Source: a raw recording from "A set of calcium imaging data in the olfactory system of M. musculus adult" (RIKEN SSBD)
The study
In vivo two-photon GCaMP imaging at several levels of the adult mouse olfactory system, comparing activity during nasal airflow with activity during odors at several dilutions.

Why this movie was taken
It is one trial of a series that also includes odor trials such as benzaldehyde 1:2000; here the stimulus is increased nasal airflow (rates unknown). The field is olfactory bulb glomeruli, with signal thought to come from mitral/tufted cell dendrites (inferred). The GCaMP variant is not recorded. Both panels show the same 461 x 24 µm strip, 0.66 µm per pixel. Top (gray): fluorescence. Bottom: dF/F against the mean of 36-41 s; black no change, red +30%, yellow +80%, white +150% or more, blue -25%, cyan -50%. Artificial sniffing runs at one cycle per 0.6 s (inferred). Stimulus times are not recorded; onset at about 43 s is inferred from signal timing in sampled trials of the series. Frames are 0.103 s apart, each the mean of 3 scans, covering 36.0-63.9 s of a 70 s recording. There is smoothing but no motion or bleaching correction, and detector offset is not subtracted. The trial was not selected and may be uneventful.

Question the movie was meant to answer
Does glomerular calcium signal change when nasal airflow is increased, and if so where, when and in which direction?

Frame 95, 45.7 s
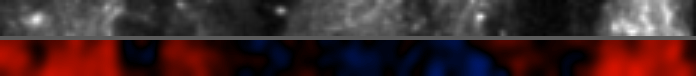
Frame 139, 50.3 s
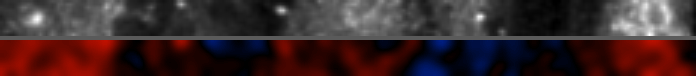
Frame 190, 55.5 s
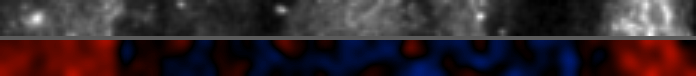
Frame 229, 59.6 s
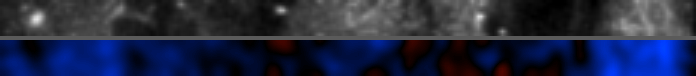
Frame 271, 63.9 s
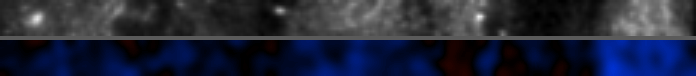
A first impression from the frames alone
Calcium returns to its pre-stimulus level, then steps below it and stays there: possible set-point adaptation exposed at stimulus end. Seen: from about 50 to 56 s the tufts pulse around their pre-onset mean, as if the response were over. At about 56.3 s they fall within a second to about -22% and stay below baseline to the end, with only partial, uneven recovery. Pre-onset troughs between sniffs were shallower, so this loss is more than missing sniff pulses; it exposes a tonic part of the resting calcium signal. Inference: if stronger airflow lasted until about 56 s, the glomerulus had cancelled a continuing drive and the undershoot shows that drive being removed. The shapes are asymmetric: the onset elevation fades in about 3 s, but the undershoot lasts more than 7 s, so one adaptation process with a single time constant fits poorly. Lasting presynaptic inhibition or slow sensory neuron recovery could explain this. A focal shift coinciding with the step remains possible.

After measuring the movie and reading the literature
Resting glomerular calcium sinks after stronger airflow ends
In one trial in one mouse, smell-processing units that brightened when nasal airflow rose faded back towards normal, then dropped below their starting level about 12 seconds later, when the airflow probably ended, and the brightest stayed low for at least 7 seconds.

No flow record or second airflow trial exists, so what follows is one event in one mouse, with the cause untested.

At about 44 s, when nasal airflow is thought to rise, areas at both ends of the strip brighten and the middle does not. The bright right-hand glomerulus fades nearly to rest (+6% per sniff cycle at 50-56 s). From about 56.25 s it falls within a second to -26%, below every pre-stimulus cycle, and is still -19% at the end. The first reader saw this correctly but tied it to one glomerulus. All 14 of 14 airflow-responsive tiles drop more than 5% below rest, against 2 of 10 unresponsive tiles. The left end falls 9-17%. There is no displacement jump or frame fault, and the middle glomerulus stays within 3%. Averaging and display cannot create the step, though they blur it.

The fall probably marks stimulus end: in both movies of this field, onset and offset are about 12 s apart. Sniff pulses just before it exceed resting size in three of six responsive regions, and only marginally in the right glomerulus (p=0.058). So adaptation to continuing flow is plausible, not shown.

Does the drop expose tonic resting calcium? The reader's trough argument does not show it, because slowly decaying pulses add up and lift the troughs. My own argument from the speed of the fall also proved fragile: decay time ranges from 0.21 to 1.31 s with the assumed start, and halved pulses could then explain anything from -7 to -28%. Two hints remain. Two left regions fall without significant loss of pulses. And in the odor trial the right glomerulus, almost without pulses, is no lower (-21%) than here with half its pulses.

Some measurements do not fit neatly. A dark strip beside the right glomerulus was declining before the step, one left area fell about 0.6 s early, and one unresponsive area rose slightly. In the odor trial the middle glomerulus, driven to +88%, returns to -3% only, so excitation alone does not guarantee an undershoot.

The strongest rival is physical: flow after the stimulus may have been weaker than before it. Lower flow reduces mitral firing in rats. Unchanged pulses in two left regions speak mildly against this, but only a flow record or repeated trials can decide.

Seconds-long inverted aftereffects are already reported for odors in mouse mitral/tufted glomeruli (PMC13066794), and airflow is known to set part of resting activity. What is left as new is the odorless airflow stimulus. The probable source paper could not be read and may plot this trace.

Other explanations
1. Airflow after the stimulus weaker than before it (valve or pressure rebound, partial nasal block); about 30%. For: responsive regions fall within about a second, and pulses shrink in R, L2 and L3b; rat mitral firing is lower at low flow (41 to 24 Hz). Against: pulses do not shrink significantly in L1 or L3. L2 pulses grow after the odor trial's stimulus, but that trial may not change flow. Cannot be excluded without a flow trace.
2. Loss of sniff-locked pulses plus slow indicator decay, without a tonic component; about 35% as an account of the depth (overlaps with 1 and the best explanation). Needs an effective decay near 0.85-1.2 s. Measured decay is poorly constrained: odor L2 0.73-0.98 s, R 0.21-1.31 s.
3. Focus or lateral shift; about 4%. No displacement jump, M and the bright spot stay flat. A slow small shift began before the step, and axial tilt confined to the sides is not strictly excluded.
4. Bleaching or laser drift; about 1% as cause of the step. M loses 3-5% gradually; this may add a few percent to the later undershoot.
5. State change or neuromodulation unrelated to the stimulus; about 5%. The shared 12 s window argues against it.

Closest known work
Nearest: PMC13066794 (opened in passages): two-photon GCaMP6f imaging of mouse mitral/tufted glomerular dendrites; glomeruli excited by an odor are suppressed after its end and suppressed ones rebound, lasting seconds or longer. Same: compartment, below-rest aftereffect, duration, both signs. Left as new: only that the stimulus is odorless airflow.
PMC8474650 (opened in passages): mitral/tufted output adapts more than sensory input; most glomeruli return to baseline after odor, 2 of 500 show off activity followed by suppression. Differs: odor.
PMC3027679 (opened in passages): deodorized nasal airflow and its rate change spontaneous mitral/tufted firing in rats, lower at low flow. Differs: steady conditions, no offset transient in the passages read.
PMC13116878 (opened in passages): resting glomerular calcium depends partly on nasal airflow; plugging a nostril lowers it. Differs: tens of minutes, no flow step.
PMC8691435 (opened in passages): bee glomeruli excited or inhibited by clean air; no offset undershoot in the passages read.
PMC4585128 (abstract opening only): glomerular habituation after 30 s odor.

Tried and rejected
Rejected: focus or motion jump; bleaching as the step; frozen frames; sniffing stopped, since pulses persist; R alone affected; a general undershoot after any excitation, since M in the odor trial is +88% and then -2.6%.
Weakened by my own checks: the fast decay (tau 0.30 s) depends on the assumed start (0.21-1.31 s), and fits in L1, L2 and L3 are unconstrained, so it no longer supports a tonic component firmly. Enlarged pulses in R before the step are p=0.058 only.
Against the reading: 2 of 10 unresponsive tiles also fall below -5% (-9% and -7%; both border responsive or drifting tissue). The dark strip at x=522-579 was already -14 to -15% at 53-56 s, and the spot near x=478 -6% at 50-53 s, so a slow decline began there before the step. L3's fall is half complete at 55.99 s, about 0.6 s before R's. M2 rises by 4-5% after the step. L3 and M in the odor trial do not undershoot clearly.
Processing: 3-scan averaging, smoothing and dF/F normalisation can blur the step time and scale its depth but cannot create a step visible in raw gray values. The excerpt stops at 63.9 s, so recovery is cut off, and only 36-43 s of rest is shown, so slower resting fluctuations are unknown. The first registration script failed and was rerun.

